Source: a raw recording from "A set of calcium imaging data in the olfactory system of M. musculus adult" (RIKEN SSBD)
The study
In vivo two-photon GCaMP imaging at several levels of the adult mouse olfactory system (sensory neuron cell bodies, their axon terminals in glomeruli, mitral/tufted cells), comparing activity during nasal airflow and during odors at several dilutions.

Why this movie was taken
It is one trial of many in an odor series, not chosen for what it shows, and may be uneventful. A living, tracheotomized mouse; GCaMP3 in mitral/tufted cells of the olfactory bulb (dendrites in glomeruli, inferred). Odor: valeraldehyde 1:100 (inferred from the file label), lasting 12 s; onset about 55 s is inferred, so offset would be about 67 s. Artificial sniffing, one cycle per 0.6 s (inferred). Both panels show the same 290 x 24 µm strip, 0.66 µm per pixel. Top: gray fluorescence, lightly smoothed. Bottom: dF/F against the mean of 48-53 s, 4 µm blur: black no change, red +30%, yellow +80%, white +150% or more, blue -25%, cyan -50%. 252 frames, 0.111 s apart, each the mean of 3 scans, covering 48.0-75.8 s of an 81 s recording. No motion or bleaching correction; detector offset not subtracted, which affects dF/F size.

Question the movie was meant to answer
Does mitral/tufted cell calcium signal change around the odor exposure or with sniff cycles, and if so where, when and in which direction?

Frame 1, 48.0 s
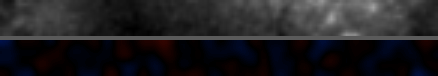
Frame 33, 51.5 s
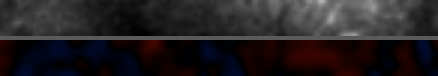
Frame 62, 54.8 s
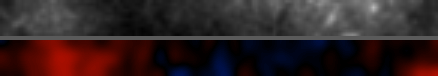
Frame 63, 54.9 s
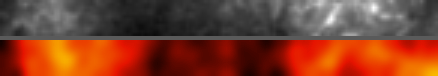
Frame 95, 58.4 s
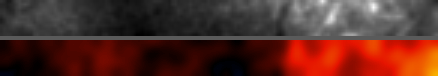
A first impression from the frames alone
Odor reversibly shifts the sniff timing of one glomerulus. Frame measurements in the notes: under airflow the dimmer glomerulus crests about 0.2 s after its neighbour, during odor only about 0.04 s after, and about 0.2 s after again once odor ends. The summary says repeats agree. Established: mitral and tufted cells differ in sniff phase, and strong drive can advance mitral firing. Inference: airflow and odor may drive different inputs or cell types in this glomerulus, so phase could report whether odor is present. The pre-odor rhythm there is only about 1.5%, so its phase is the weak point.

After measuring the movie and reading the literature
Odor shifts one glomerulus's sniff timing, then reverses
In 4 of 4 repeat trials of one field, a faint sniff-locked signal in one olfactory-bulb glomerulus peaks about 0.2 s later than its neighbour in plain air, almost together with it (0.04 s later) during one odor, and late again afterwards; why this happens was not tested.

The olfactory bulb receives a rhythm from each sniff even when air carries no odor. Does one glomerulus change its place in that rhythm when odor arrives?

What could not be tested comes first. There is no airflow-off, other-odor or other-dilution movie, no sniff trigger and no cell-type label, and all four trials share one field. The claim covers one pair of glomeruli.

Within that, the timing change is there in 4 of 4 trials. In plain air the dimmer glomerulus crests 172 ± 23 ms after its brighter neighbour, during valeraldehyde 41 ± 2 ms after, and afterwards 211 ± 13 ms (mean ± sd). On a fixed sniff clock the dim glomerulus advances by about 180 ms and goes back; its neighbour moves too, by 40-50 ms. The airflow rhythm is weak, 4-6% of baseline, but 6-10 times its standard error. Its phase is uneven: half-periods differ by up to 69 ms, and the margins of the glomerulus are less delayed. Three-scan averaging is the same in every period and cannot create this.

The serious rival is movement. A 2.6 Hz rhythm, probably breathing or heartbeat, brightens the dim glomerulus by 3%, in a pattern resembling the odor response (0.75). As a motion template it alone fits 69-72% of the airflow pattern, the odor map 85-88%; together, nearly all goes to the odor map, still late. Vertical displacement at the sniff rate is smaller than at 2.6 Hz in 8 of 8 comparisons, but horizontal displacement is larger in 7 of 8. Calcium is favoured; axial motion is not excluded (about 12%).

The interpretation is only partly supported. Separate drives for air and odor fit, and simple addition suffices: subtracting the airflow vector leaves an odor response at nearly the same early time. Nothing need be re-timed. Whether the late crest is delayed excitation or recovery from suppression is open; clean air suppresses some tufted cells (PMC6597857). Mechanosensation, cell types and a coding role for phase are untested; the four- to seven-fold amplitude rise already signals odor.

This is probably not new. The nearest paper I opened, PMC7378796, reports sniff-locked M/T calcium without odor. The likely source, Iwata, Kiyonari and Imai 2017, names mechanosensory-based phase coding in its title; I could not open it, and from memory it reports odor-evoked phase shifts.

One side detail: in 4 of 4 trials the bright glomerulus's airflow rhythm is reduced early after odor and partly recovers, while the dim one's is largely kept.

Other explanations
1. Tissue motion makes the airflow rhythm in the dim glomerulus. About 12%. For: a 2.6 Hz rhythm, probably breathing or aliased heartbeat, modulates the dim glomerulus by about 3%; its map resembles both the sniff map (0.71) and the odor map (0.75), so the two are hard to separate. Motion alone explains 69-72% of sniff-pattern power in the dim region, odor map alone 85-88%. Sniff-rate dx is 0.055-0.105 um and exceeds the 2.6 Hz dx in 7 of 8 trial-periods. Against: sniff-rate dy is smaller than at 2.6 Hz in 8 of 8 (0.05-0.14 versus 0.17-0.26 um); with both maps fitted, 0.96-0.97 of 1.05-1.07 counts go to the odor map and 0.08-0.11 to motion, the odor part lagging 221-256 ms; in-plane gradients alone explain 9-10%. Axial sniff motion is not excluded.

2. Inhalation-locked suppression, the crest being recovery from a dip. About 30% as the sign of the airflow response; the phase change would stand. For: clean-air suppression in 21 of 231 superficial tufted and 2 of 89 mitral cells (PMC6597857); the dim signal dips after odor. Against: lag is 150-224 ms, not the 300 ms of a simple inversion.

3. Strong drive advances firing within one input. About 20%, overlapping the best explanation; needs dilutions.

4. Noise or leakage. Under 2%: 4 of 4 trials agree.

5. Averaging, clipping or display. Under 1%. Each frame averages 3 scans (0.111 s), 5.4 frames per sniff, identical before, during and after odor and in both regions on the same lines. It blunts crests but cannot give one region a condition-dependent delay. The excerpt spans all three periods. Zero-clipping is under 1% in the part of the dim region checked.

6. Haze from the bright glomerulus. Unlikely: intervening tissue has another phase and low amplitude.

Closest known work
Nearest opened: PMC7378796. Same: sniff-locked M/T calcium without odor, mechanosensory rhythm as its basis; cites Iwata for a phase advance with faster airflow. Differs: the passages read do not compare air with odor in one glomerulus. What is left beyond it is the reversible air/odor/air phase change in one glomerulus, which the unopened source paper probably reports.

Closest overall: Iwata et al. 2017 Neuron (no PMC id found; not opened; title verified). Probable source; differences could not be checked.

PMC6597857 (opened): artificial inhalation; clean-air responses and suppression in some tufted and a few mitral cells. Differs: clean-air latencies too rare to compare.

PMC8059884 (opened): OSN inputs have glomerulus- and odorant-specific latencies. Differs: measures glutamate input.

PMC3027679 (opened): nasal flow rate reshapes rat M/T odor responses. Differs: flow rate is varied.

PMC10957668 (opened): mitral and tufted cells fire at different respiratory phases. Differs: a review.

PMC13116878 (opened): basal glomerular activity partly airflow-evoked. Differs: no phase measurement in the passages returned.

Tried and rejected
- In-plane motion: gradient regression explains 9-10% of the dim sniff pattern. Displacement inside the dim ROI was too weak and activity-contaminated to use; one contaminated estimate reached 0.5 um during odor.
- Motion template from the 2.6 Hz rhythm: adds almost nothing once the odor map is in the model, but the two maps are correlated (0.75), so this lowers motion without excluding it.
- Off-frequency null: mean 0.8%, maximum 2.9-3.0%, attributed to the 2.6 Hz rhythm.
- Repeated or frozen frames: none (minimum mean frame difference 5.2 grey levels).
- The sliding fit at the odor borders (54-56 s) is distorted by the onset step and was not interpreted.
- The searches did not find the source paper or another report of the exact effect.

